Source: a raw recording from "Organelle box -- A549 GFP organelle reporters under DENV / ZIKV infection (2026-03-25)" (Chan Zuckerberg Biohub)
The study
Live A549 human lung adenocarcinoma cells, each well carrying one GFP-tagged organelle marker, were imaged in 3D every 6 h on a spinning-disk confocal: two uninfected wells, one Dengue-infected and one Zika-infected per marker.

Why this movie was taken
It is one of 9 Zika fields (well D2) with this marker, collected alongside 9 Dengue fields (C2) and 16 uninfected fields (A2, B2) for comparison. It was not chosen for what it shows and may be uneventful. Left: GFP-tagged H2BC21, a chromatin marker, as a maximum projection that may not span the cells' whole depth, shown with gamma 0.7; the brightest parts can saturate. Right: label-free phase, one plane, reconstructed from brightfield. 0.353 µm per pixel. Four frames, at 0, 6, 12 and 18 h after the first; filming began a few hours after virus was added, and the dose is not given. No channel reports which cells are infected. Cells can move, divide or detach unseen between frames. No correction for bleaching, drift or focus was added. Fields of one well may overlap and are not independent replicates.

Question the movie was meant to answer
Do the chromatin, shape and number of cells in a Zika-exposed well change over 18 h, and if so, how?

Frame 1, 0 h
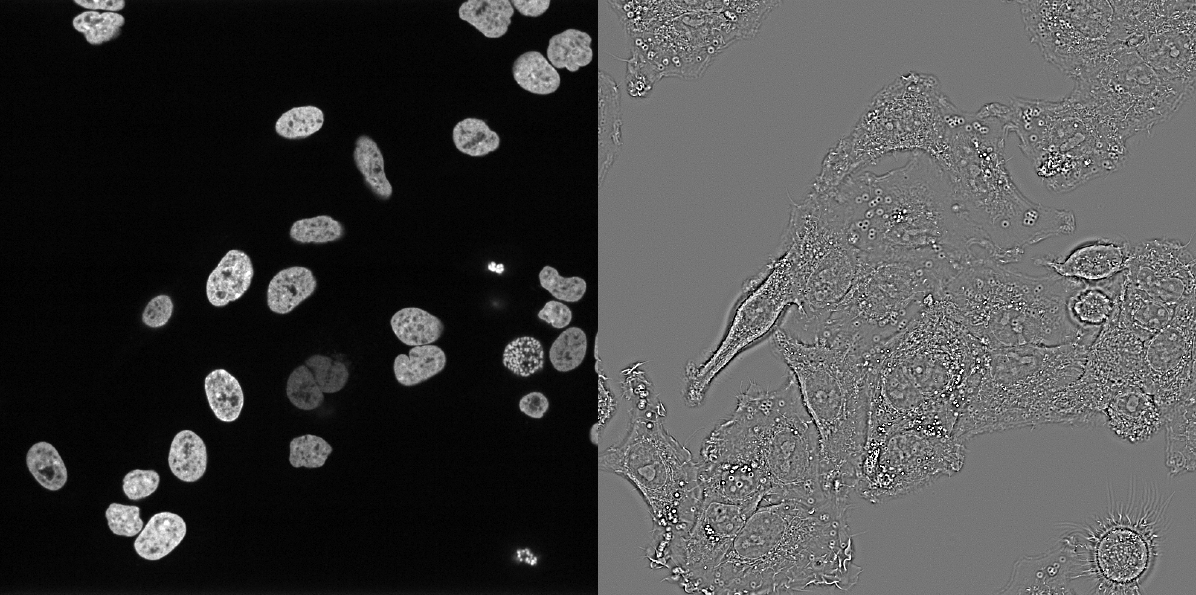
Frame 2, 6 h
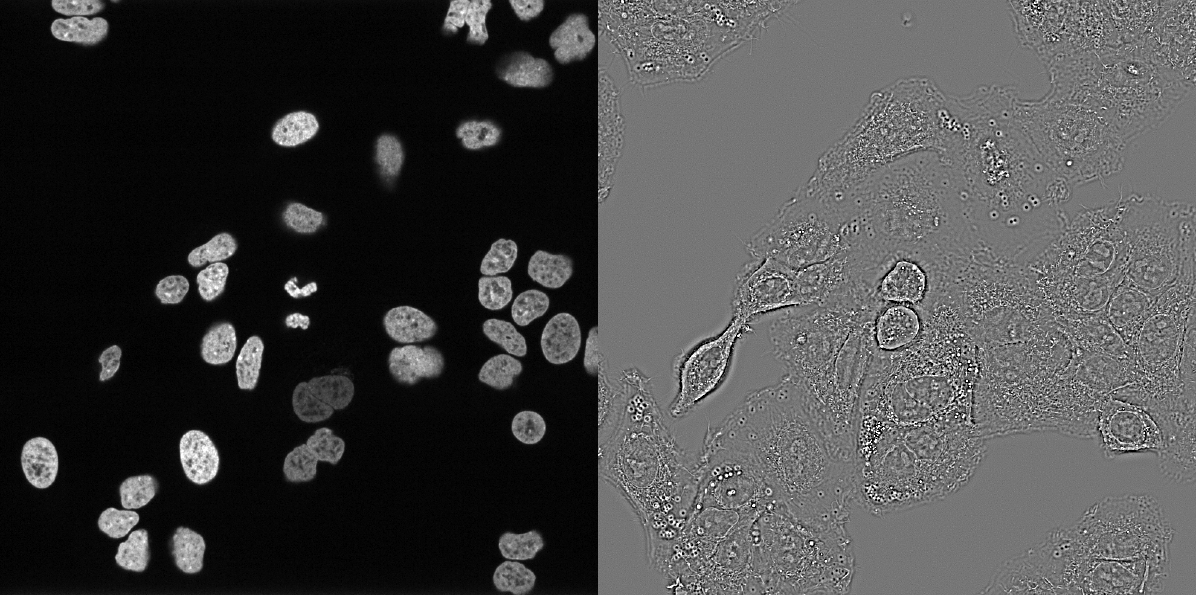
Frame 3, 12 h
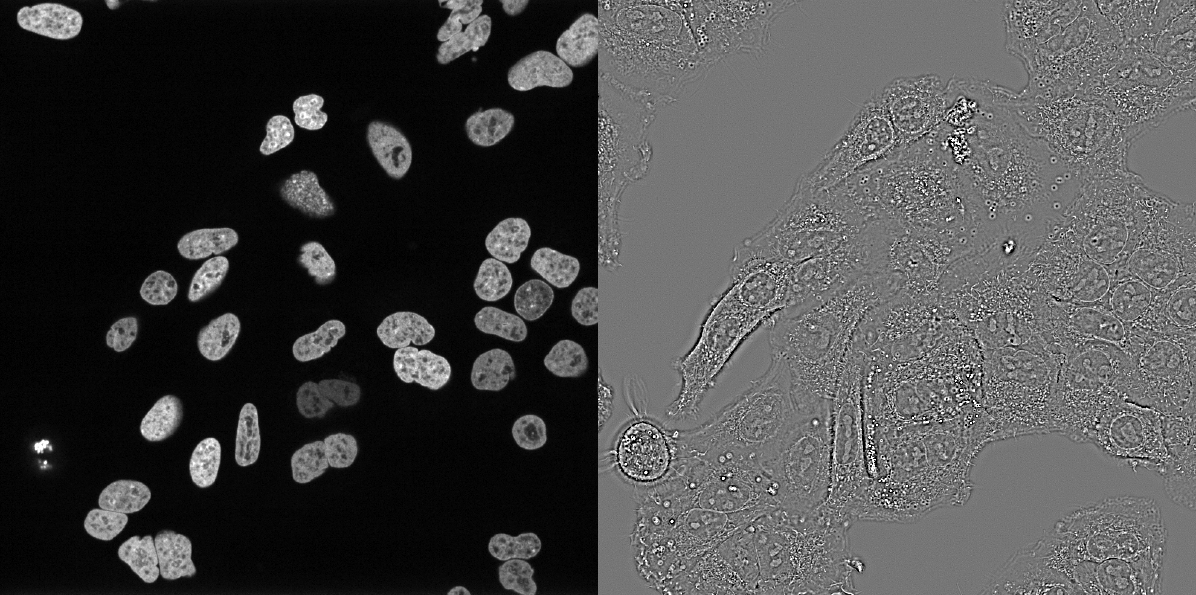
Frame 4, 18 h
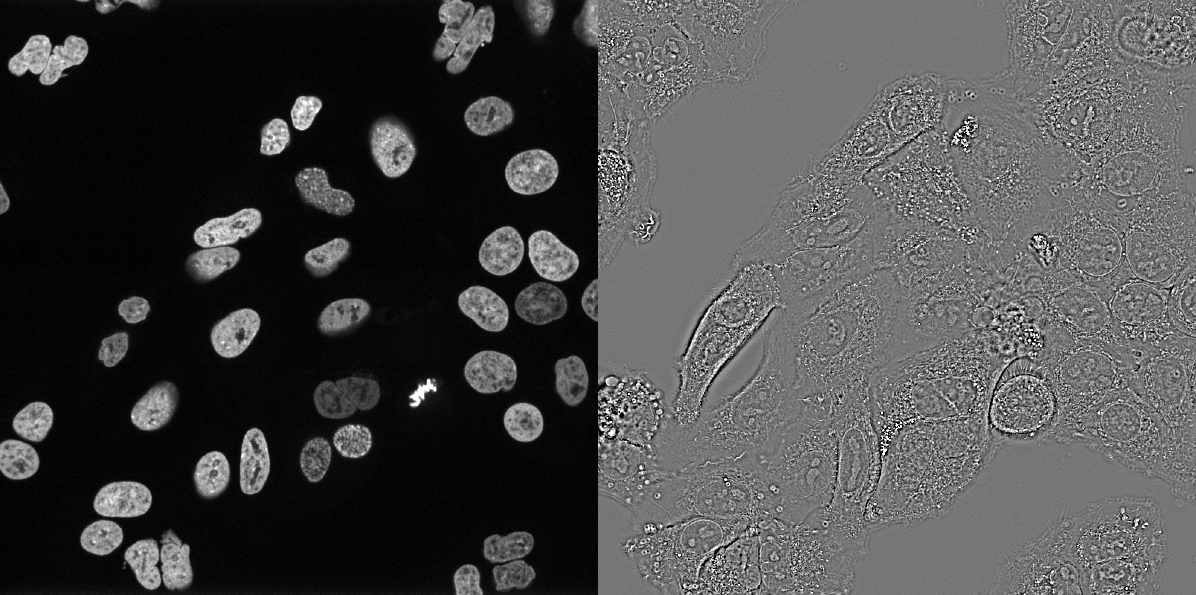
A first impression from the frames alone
Twin nuclei formed within 18 h become granular together, possibly a synchronous and early second prophase in a binucleate cell. One nucleus at 0 h is replaced by two touching nuclei at 6 h with no clear border between them. At 18 h both have finely granular chromatin without visible nucleoli, much like the prophase nucleus at 0 h. Nuclei sharing cytoplasm are known to enter mitosis together. Two points merit a second look: cytokinesis may have failed without blocking the cycle, and the return to prophase would come less than 18 h after the first division. The two nuclei differ in size and brightness at 18 h, so shared stress condensation is an alternative.

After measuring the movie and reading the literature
Twin nuclei may begin dividing again together
In one pair of nuclei that replaced a single visible nucleus in a Zika-exposed lung-cancer culture, one nucleus looks about to divide at 18 hours and its partner only weakly so, and the film cannot show that they share one cell, that they formed during filming or that the virus matters.

The tests that would decide this (phospho-H3, a membrane channel, the 3D stack, an infection marker) could not be run, so the claim is narrow: in one pair, in one of six movies, at one time point, one nucleus looks like early prophase and its partner may.

One visible nucleus at 0 h is replaced by two touching nuclei at 6 and 12 h; at 18 h they lie apart, both finely grained. Fine chromatin contrast rises from 0.14-0.17 to 0.22 in both, 7th and 10th of 638 nuclei. In the separate label-free channel the right nucleus drops to the 1st percentile of nucleolus-scale contrast, beside two clear prophase controls; the left only to the 10th.

Several measurements go against prophase in both. In a coarser band the right nucleus is ordinary (45th percentile; left 81st) while controls are at 98.5 and 99.4. Four of the ten highest combined scores are not prophase, so the left nucleus's 9th rank is not specific. Equal in signal at 6 h, the two differ 1.65-fold at 18 h.

A shared cell is unproven. No border stands out at 12 or 18 h, but at 6 h a line lies at the 2nd percentile of random paths, partly along the touching envelopes, and the known border is only at the 10th at 18 h. Pressed-together sister cells fit as well.

Formation during filming is unproven. Summed daughter signal (1.36 of the mother) fits four other 1-to-2 replacements (0.96-1.46), of which one was caught in anaphase and three are inferred; but the mother is smaller than all four, summed daughter area (1.71) exceeds theirs (1.08-1.53), and granule clusters persist. The maximum projection may not span the cell, and a faint patch at 0 h leaves room for a hidden nucleus. Saturation and focus do not explain the grain; downsizing and compression could modify it, though neighbours look normal.

No such pair appeared in 0 of 5 other movies. One event carries no information about virus effect.

No paper accompanies the record. The nearest opened paper shows binucleate bronchial cells dividing again after cytokinesis failure; binucleation and out-of-step nuclei are also known, and A549 controls double in 19 h, so 12-18 h would be quick but not remarkable (inference). Zika mitotic defects are reported in neural progenitors, of other types. What would remain new is only the interval and the setting. The archived 3D stack, searched for a membrane and for a second nucleus at 0 h, is the next test.

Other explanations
The alternatives below and the 0.4 above sum to 1.
1. Only the right nucleus is in early prophase; the left looks grainy because it is dimmer or thinner, whatever their origin: about 0.3. For: left signal falls from 349 to 215, keeps dark patches, 10th phase percentile, score not specific at its rank. Against: its fine contrast rises from 0.144 to 0.218 together with the right.
2. Both are near mitosis, but the second nucleus already existed at 0 h outside the projected depth: about 0.15. For: supposed mother 1258 px (31st percentile of its frame; the other four 1525-2122 px), summed daughter area/mother 1.71 against 1.08-1.53, a faint blurred patch near (325,408) at 0 h, gone later, persisting granules and outline. Against: the patch is small, adjoins the dim pair and may belong to it; no second outline in phase at 0 h. If true, there is no short cycle.
3. Shared stress or virus-linked condensation without mitosis: about 0.1. For: Zika well; grain unlike the coarse prophase controls. Against: smooth round nuclei, spread cell, no blebbing; infection unknown.
4. Focus, noise, projection or compression artefact: about 0.05. Against: neighbours keep nucleoli, sharpness steady, and phase, a separate channel, agrees for the right nucleus.
Within the main reading, apposed sister cells rival a binucleate cell equally (0.2 each).

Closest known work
Nearest opened: PMC5355243 (passages): live imaging of human bronchial and mesothelial cells in which asbestos causes cytokinesis failure and the binucleate cells then divide in bipolar or multipolar mitoses. Same: binucleate cells re-enter mitosis. Differs: asbestos, other cells, re-entry followed rather than inferred. Left as new, if real: only the short interval (at most 18 h) and the Zika-exposed A549 setting.
PMC5438690 (opened, passages): failed separation gives binucleate HeLa, Hek293 and TSA/pc cells in spheroids; no paired prophase in passages read.
PMC5412395 (opened, passages): review, v-Src cytokinesis failure and binucleate cells.
PMC6721583 (opened, passages): nuclei out of step in micronucleated or fused cells, with forced early condensation; relevant to unequal condensation.
PMC6039982 (opened, passages): A549 control doubling time 19 h and sister correlations.
PMC5180086 (opened, passages): Zika-infected neural progenitors with laggards, micronuclei and multipolar spindles; no paired prophase in passages read.
PMC8823707 (not opened, abstract only): nucleolar changes in earliest prophase, consistent with the phase fading.
PMC2172377 (Uetake and Sluder 2004, title cited; not in the open collection).

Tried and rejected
Fine/coarse texture ratio did not isolate prophase nuclei. Mid-band texture finds both control prophases but not the right target nucleus, and counts against full prophase. First ridge-path script failed on a library argument and was rewritten; its result was indecisive. Integrated GFP as a DNA measure cannot separate division from a hidden nucleus (sums 0.96-1.46 of the mother). The second-nucleus patch at 0 h could not be resolved. Four listed movies were not opened (limit of five).

